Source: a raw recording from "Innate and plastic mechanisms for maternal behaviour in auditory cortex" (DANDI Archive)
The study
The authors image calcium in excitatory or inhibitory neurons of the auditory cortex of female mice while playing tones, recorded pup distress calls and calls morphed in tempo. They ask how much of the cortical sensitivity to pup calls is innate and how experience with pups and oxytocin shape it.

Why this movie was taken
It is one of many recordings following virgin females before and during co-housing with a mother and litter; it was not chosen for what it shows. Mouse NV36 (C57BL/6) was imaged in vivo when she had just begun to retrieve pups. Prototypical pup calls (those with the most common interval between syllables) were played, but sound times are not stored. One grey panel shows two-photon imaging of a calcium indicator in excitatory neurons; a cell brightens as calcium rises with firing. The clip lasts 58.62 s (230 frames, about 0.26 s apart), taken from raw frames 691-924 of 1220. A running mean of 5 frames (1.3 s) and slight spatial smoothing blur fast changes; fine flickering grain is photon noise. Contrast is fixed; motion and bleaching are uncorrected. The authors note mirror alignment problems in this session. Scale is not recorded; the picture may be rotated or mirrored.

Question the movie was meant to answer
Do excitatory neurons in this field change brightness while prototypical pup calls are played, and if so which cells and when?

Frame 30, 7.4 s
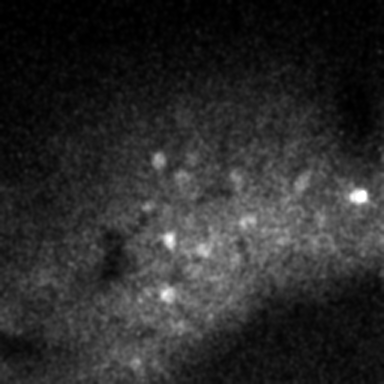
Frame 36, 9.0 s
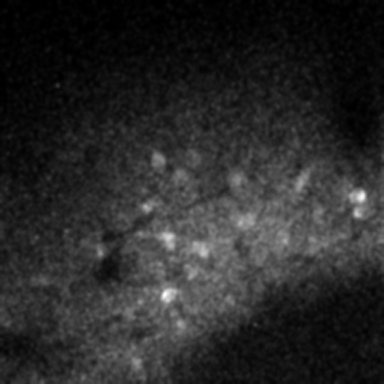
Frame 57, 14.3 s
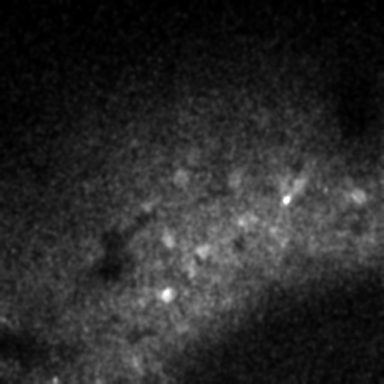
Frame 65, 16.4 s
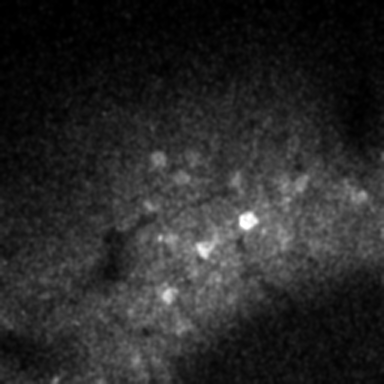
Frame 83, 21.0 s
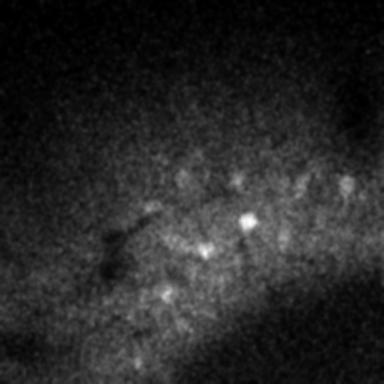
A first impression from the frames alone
All six clear calcium peaks of the border neuron follow a tissue jog by about 0.8-1.3 s, but only about half the jogs evoke one. Seen: the notes put peaks at 7.9, 17.2, 29.2, 41.0, 51.7 and 55.8 s, and jogs at 6.9, 16.1, 28.4, 39.9, 50.4 and 55.0 s. No clear peak occurs without a preceding jog. Jogs at 3.3, 11.3, 20.7, 24.1, 35.3 and 46.1 s have none, so hits and misses roughly alternate until the end. The cell stays round and in place while it rises and decays over seconds, longer than a jog lasts. Inference: one hidden event (a call, a startle-like twitch, an arousal pulse) may drive both movement and this cell. The misses could reflect adaptation, a second stimulus type or a changing brain state. This near one-to-one locking is tighter than the general clustering in the notes. Caveat: jog times were read by eye after the cell events were known, and there are only twelve.

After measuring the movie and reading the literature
Brain cell fires with half of small jolts
In one minute of mouse auditory cortex imaging, all six clear calcium surges of one neuron came around a tiny sideways shift of the tissue, but six of the twelve shifts drew little or no response, other cells rose with the shifts too, and the link did not repeat clearly in a second recording of the same cell.

A quiet excitatory neuron at the dim border of this field fires six large, seconds-long calcium transients in a minute. All six peak within 0.5-1.3 s after a sideways jog of the tissue, and six of the twelve jogs have no such transient. The tests that would settle why cannot be run: there is no sound log, no behaviour record and no unaveraged data. The one repeat available, the same soma in a companion recording, came out against a firm rule: one of three transients follows a clear jog.

The observation itself is real. Jogs detected without cell traces match the reader's list. They persist when every active cell is masked and when each image half is registered alone, so brightening cells do not fake them. The cell stays round and in place, inactive neighbours stay steady, and background structure is equally sharp at hits and misses. The averaging does matter for timing: a five-frame mean alone moves the peak of a sharp transient half a second late and its onset half a second early. The measured calcium rise is nearly simultaneous with the jog, so 'follows by 0.8-1.3 s' is not a biological delay.

The statistics are mixed. The window test gives p = 0.009 and the interval shuffle 0.002, but lag spread gives 0.06, the vertical displacement 0.13-0.26 and cross-correlation 0.11, for a cell picked after viewing.

The jogs are not private to this cell. Four of six other active cells rise with them, as does neuropil with bright cells masked out. Both are significant at hit jogs and not at misses, though the direct hit-miss comparison of the other cells is not significant (p = 0.13). With neuropil and the other cells regressed out, the border cell's link falls to p = 0.074. Among the five other movies, one has a nominal population excess at jogs and four have none.

What is seen is a co-occurrence of tissue movement and population activity in one clip. That a twitch or arousal pulse underlies it, or that a call sets it off, is untested. Zimmer-Harwood and colleagues measured the like directly: brief twitches, spontaneous or sound-triggered, engage a small share of excitatory auditory cortex neurons, many of which respond to only one kind. Only the pup-call setting is left as new. Adaptation is weakly suggested by calcium before the jog (p = 0.065) and contradicted by the last transient. The source paper could not be opened. The practical message is caution: pup-call responses in this clip may be mixed with movement-linked activity.

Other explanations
1. Chance alignment of a sparse cell with frequent jogs (12 in 59 s), chosen after viewing: about 20% for this cell. For: lag spread p 0.06, no firm repeat in rec_15980929. Against: window p 0.009, interval shuffle p 0.002, other cells and neuropil also rise.
2. A pup call drives the cell and a movement: about 30%, overlapping with the main explanation. For: calls were played, and sounds are known to evoke movements. Against: no convincing periodicity of jogs (best period 1.56 s, p 0.076; 4-5 s range p 0.77), though the stimulus need not be periodic. The deciding test, sound times, cannot be run.
3. Focus shift, sideways motion, or brightening cells fooling the registration: under 5%. Against: checks, and the masked and half-image registrations.
4. Adaptation explains the misses: about 20%. For: pre-jog calcium lower at hits (median 49.5 vs 146, p 0.065). Against: the 55.0 s hit started at 439; the 24.1 and 35.3 s misses started at 101 and 120.
5. Different calls give hits and misses: untestable without the sound log.

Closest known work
Nearest: PMC13326863 (opened), Zimmer-Harwood et al. 2026. Same: two-photon imaging of excitatory layer 2/3 neurons in mouse auditory cortex; brief whole-body twitches with whisking, spontaneous or tone-triggered; 399 of 6,359 neurons (6.3%) modulated by spontaneous whisking; 40% of modulated neurons not significantly modulated at sound-triggered whisking despite being excited at spontaneous whisking. Differs: measured behaviour and sound, pure tones, thousands of events. Left as new here: only a pup-call playback setting in a newly retrieving female, with movement inferred from image displacement.
PMC9905016 (passages opened): sounds evoke small movements that predict activity in visual cortex; different area, electrodes.
PMC10499203 (passages opened): heterogeneous locomotion coding in excitatory auditory cortex neurons; locomotion, not jogs.
PMC8387235 (passages opened): pup-call responses in co-housed virgins; the passages read do not concern movement-locked activity.
PMC13431271 (not opened, abstract only): auditory cortex activity during pup contact.

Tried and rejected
Focus shift or sideways motion (rejected). Registration driven by brightening cells (rejected). Regular stimulus clock (not supported). Larger jogs at hits (no, p 0.47). Strict alternation (9 switches, p 0.067). A resolved lag of calcium behind the jog (rejected: the running mean alone can delay a peak by 0.5 s). A lock private to this cell (not supported). Displacement-trace cross-correlation (not significant, p 0.11). The first registration script failed and was rewritten. The automatic detector missed the 16.4 s jog in the main movie.

